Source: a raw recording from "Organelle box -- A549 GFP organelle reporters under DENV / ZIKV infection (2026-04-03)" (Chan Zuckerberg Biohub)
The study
Live A549 human lung adenocarcinoma cells, each well carrying one GFP-tagged organelle marker, are imaged in 3D by spinning-disk confocal under dengue virus, Zika virus or no infection (two uninfected replicate wells).

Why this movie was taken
It is one of 8 dengue-well fields (well C4) filmed with this marker; 9 Zika and 17 uninfected fields share its layout, scale, frame spacing and fixed contrast. The collection is a systematic time course, and this field was not chosen for what it shows. Left panel: GFP-tagged RPL36, a ribosome marker, as a maximum projection that may not span the whole cell depth, reduced in size, gamma 0.7; the brightest parts can saturate. Right panel: label-free phase of the same field, one plane, reconstructed from brightfield. Scale 0.352 µm per pixel. Only 4 frames, at 0, 6, 12 and 18 h after the first; filming began a few hours after virus was added, dose not given. No channel reports which cells are infected. Cells can move, divide or detach unseen between frames. Bleaching, drift and focus are not corrected. Fields of one well may overlap and are not independent replicates.

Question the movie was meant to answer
Do the distribution or brightness of the ribosome marker, or the cells' form and number, change over 18 h in the dengue-virus well, and if so how, compared with the uninfected and Zika wells?

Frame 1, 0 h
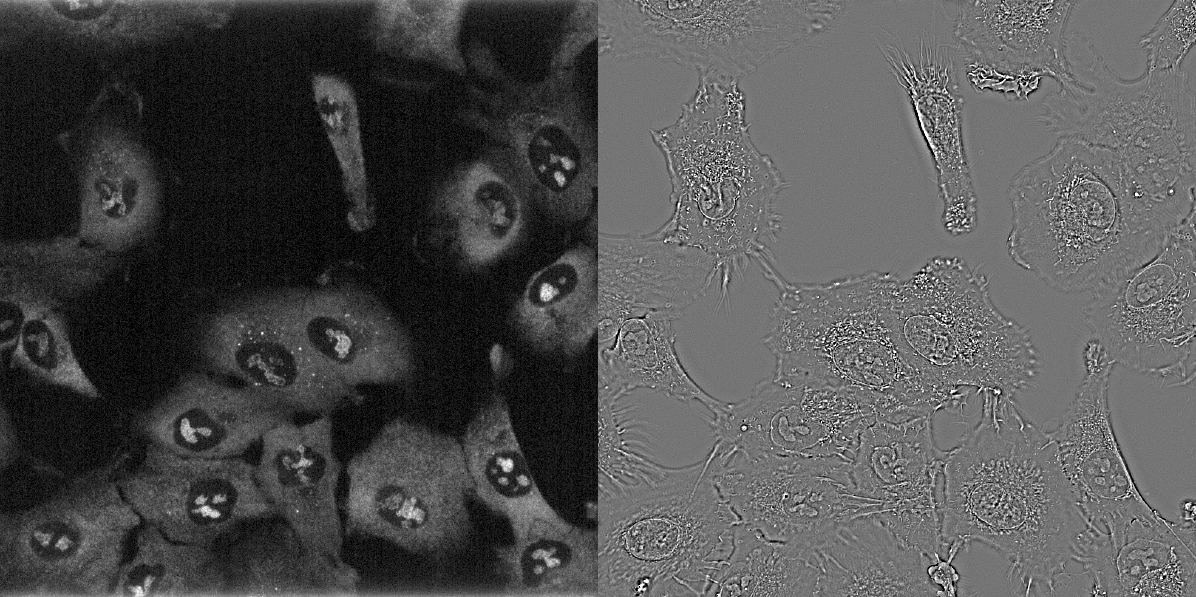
These A549 cells are making ribosomes and using them. Ribosomal proteins such as RPL36 are made in the cytoplasm, imported into the nucleus and built onto new rRNA in the nucleolus, and the finished large subunits are exported to translate mRNA, free or on the ER. The tagged RPL36 fits that circuit: it is concentrated in irregular, lobed nucleoli, sparse in the surrounding nucleoplasm, and spread through the cytoplasm, as expected if subunits leave the nucleus soon after assembly. The fluorescence cannot tell translating ribosomes from idle subunits or unassembled protein.

Dengue depends on this machinery. Its RNA is translated at the ER, and in other work infection remodels ER membranes, represses host translation and sends some capsid protein into nucleoli. The movie therefore tests whether nucleolar or cytoplasmic RPL36 shifts, and whether cells shrink or detach.

At this first time point most cells are spread and attached, in a loose patchwork with open gaps, and phase shows intact nuclei and ruffled or spiky edges. One narrow, isolated cell bears fine fibres at one end, probably retraction fibres of a migrating cell. A neighbouring pair has small RPL36 puncta around its nuclei, possibly lysosomal or aggregated protein. Nothing here identifies infection, and early infected cells could look just like these.

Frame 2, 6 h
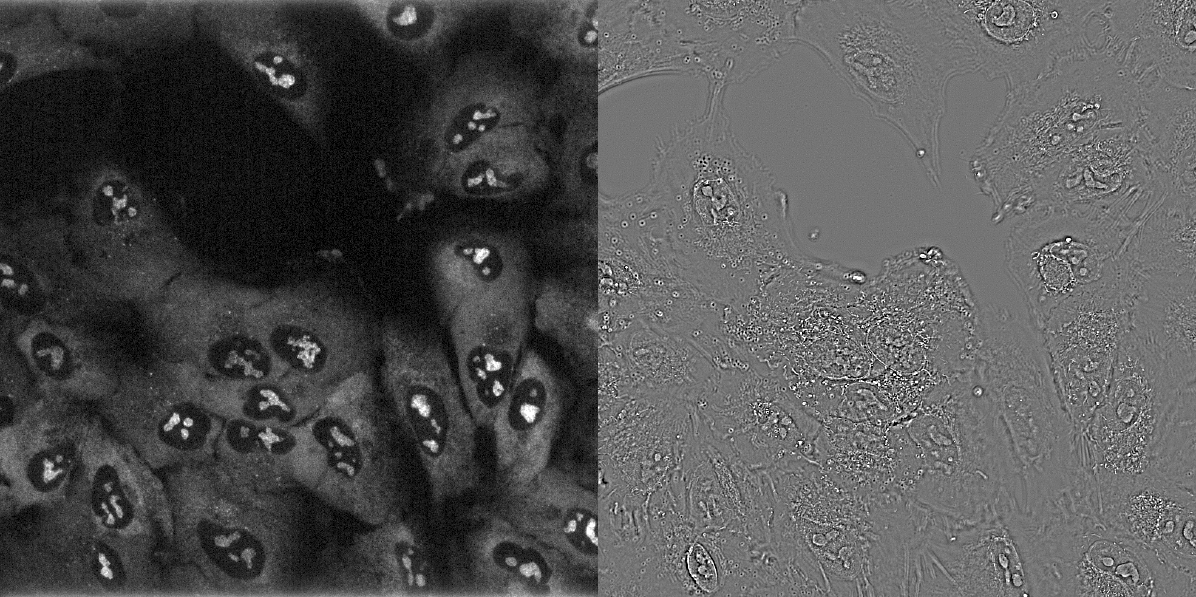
The cells are crowding together, with no sign of dying back. About 18 nuclei were in view at 0 h and nearly 30 are now, and spread cells have closed many of the gaps, leaving one large bare area. A549 cells usually double in roughly a day, so division alone probably cannot explain this rise; cells moving in from outside the field likely contribute. Uninfected fields also fill in over the same six hours, so this is ordinary growth and spreading rather than a response to virus. No mitosis is caught, and the narrow isolated cell cannot be traced.

RPL36 keeps its layout: lobed nucleoli, sparse nucleoplasm and diffuse cytoplasm, so ribosome assembly and export appear intact. The typical nucleolus is about a fifth brighter, but that lies within the spread between cells, and nucleoli in two uninfected fields shift the same way, so it is no evidence of dengue raising subunit production. The central pair, probably the one with puncta, now shows fewer puncta but denser granules in phase. A cell at the gap's edge has a ring of round vesicles or droplets beside its nucleus, around a granular centre, while RPL36 still fills its cytoplasm; this may be early organelle swelling.

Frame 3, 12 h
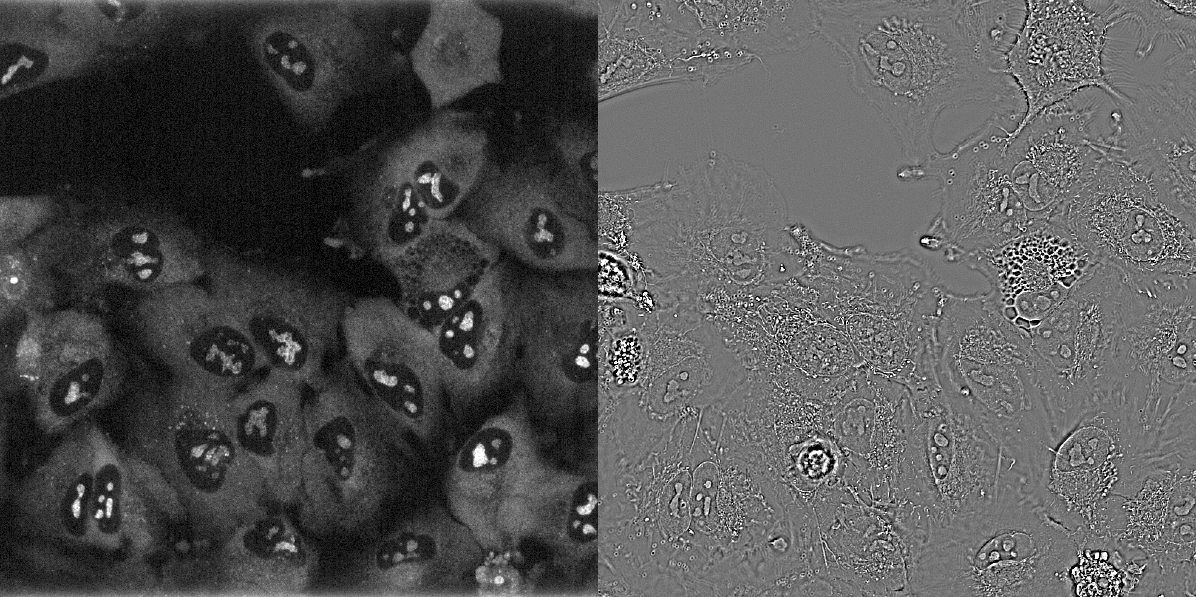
Damage has now appeared in a few cells, while most keep assembling and exporting ribosomes. Beside the gap, one cell has filled with round vacuoles that exclude RPL36 and crowd its nucleus to one side, yet its nucleoli, now rounded, remain bright. It lies just below the same two nuclei as the cell with the vesicle ring at 6 h and has the same granular centre, so it is probably that cell, with its vesicles enlarged and multiplied. The vacuoles could be swollen ER, endosomes or lipid droplets; Zika swells ER into vacuoles in other work (PMC6971992), but stressed uninfected cells can also vacuolate. At the lower edge, a shrunken, blebbed cell holds bright RPL36 clumps and is probably dying; compact granular bodies elsewhere, two of them with RPL36, may be dead cells or fragments.

Near the top, a cell has pulled in, leaving retraction fibres, and RPL36 fills it with no nuclear void or bright nucleoli. It is probably in mitosis, when the nuclear envelope and nucleoli disassemble: phase shows coarse rods where the nucleus would be, likely condensed chromosomes, and uninfected fields contain cells of the same form.

The crowding has not continued: roughly 25 nuclei are in view, down from nearly 30, and the gap persists. Migration and death could both contribute, and infection remains unproven.

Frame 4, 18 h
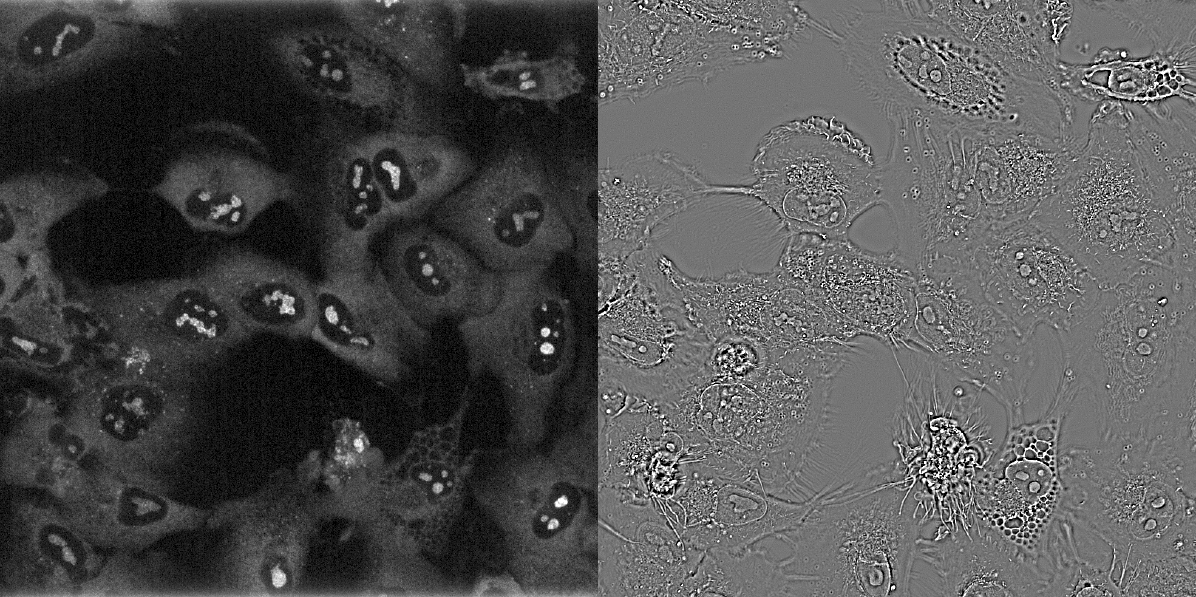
Vacuolation is striking new cells, while most keep the same RPL36 circuit and one earlier case has probably recovered. Below the same paired nuclei as at 12 h now lies a well-spread cell whose nucleus holds one large nucleolus between two small ones, the pattern of the vacuolated cell. It has no vacuoles, so swelling may be reversible, though the match rests on position and nucleolar pattern.

About three other cells are vacuolated. One near the bottom is packed with vacuoles that squeeze its cytoplasmic RPL36 into thin strands. One at the top can be traced by its four nucleoli: at 12 h it had only small vesicles at one side of its nucleus, and now vacuoles ring it. One at the upper right is also shrunken. All keep defined nucleoli, so vacuolation does not require nucleolar breakdown.

Beside the lowest one, a cell has collapsed into a spiky, blebbed mass with clumped RPL36, probably dying, and smaller granular bodies, one of them spiky, lie among cells on the far side of the new gap. This bare area has opened where cells were spread at 12 h, likely through retraction or loss, and nuclei number just over 20. Elsewhere a cell with a ruffled edge now occupies the old gap, so motility persists.

The cell read as mitotic at 12 h cannot be traced, and no clear daughters are seen; division takes about an hour, so daughters could have moved apart or been lost. Late infection could explain the damage, but no channel shows which cells are infected.

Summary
A549 cells import RPL36 into the nucleus, assemble it into large ribosomal subunits in nucleoli and export these to the cytoplasm. Throughout, most cells show the matching steady state: bright nucleoli, sparse nucleoplasm and diffuse cytoplasm. Still frames cannot measure assembly or export rates.

At 0 h the cells form a loose patchwork of about 18 nuclei. By 6 h nearly 30 are in view, probably through migration as well as division, and one cell has a ring of perinuclear vesicles. At 12 h about 25 nuclei remain; probably that same cell is packed with vacuoles that exclude RPL36, a blebbed cell holds RPL36 clumps, and another cell is probably in mitosis. At 18 h just over 20 nuclei remain. The first vacuolated cell has probably recovered, about three others are vacuolated, all with nucleoli, and a collapsed, spiky cell, probably dying, borders a newly bared area. A ruffled cell occupies the old gap, so motility persists. Dengue could drive this damage by burdening the ER, but no infected cell is identified.

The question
The movie answers this partly. RPL36 keeps its overall distribution in most cells at all four times. Nucleoli look somewhat brighter at 6 and 12 h than at 0 h, but within the spread between cells, and two uninfected fields brighten likewise from 0 to 6 h. Distribution changes clearly only in a minority: vacuoles reduce cytoplasmic RPL36 to thin strands, and collapsed cells hold clumps (12 and 18 h). Number rises by 6 h, then falls to 18 h, with movement and loss unseparated.

Compared with three uninfected fields from both control wells, this field differs late. Those fields keep filling in until 18 h, reaching more than 30 nuclei with few gaps, and show no comparable vacuolated cells or clumped, collapsed ones. A second dengue field also has vacuolated cells and compact bodies by 18 h, yet its gaps close, so the reopened gap may be local. One Zika field shows many cells with round voids lacking RPL36, and some compact bodies, at 18 h. Vacuolation is therefore associated with the virus wells, but with so few fields, one well per virus and no infection label, it is not proven to be caused by dengue.

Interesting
1. Vacuolated cells keep compact, RPL36-rich nucleoli (12 and 18 h), and one probably lost its vacuoles within six hours. Vacuolation may be reversible stress rather than a committed step to death; in other work Zika's ER-derived vacuoles lead to a paraptosis-like death (PMC6971992). Confidence is moderate, because the recovered cell is matched by position, neighbours and nucleolar pattern. Film every few minutes with ER, endosome and lipid-droplet markers, then stain for viral envelope protein or double-stranded RNA.

2. At 18 h uninfected fields contain several nuclei, often in pairs, with many tiny RPL36 spots, probably daughters rebuilding nucleoli after mitosis; this field shows none clearly. Division may be reduced here, though one probable mitosis was caught at 12 h. Confidence is low with so few fields. Count mitotic and early post-mitotic nuclei blind across all wells, with a DNA label.

3. One pair of nuclei can be followed beside the gap: about 18 µm apart with a faint border between them at 6 h, abutting at 12 h, and still abutting at 18 h with unchanged nucleolar patterns. They are therefore unlikely to be daughters newly divided at 12 h; neighbours pressed together or overlapping, or cell fusion, fit better. Uninfected fields have paired nuclei too, so this need not involve virus. Confidence is moderate for the pairing, low for the cause. A membrane label and 3D stacks would separate these.

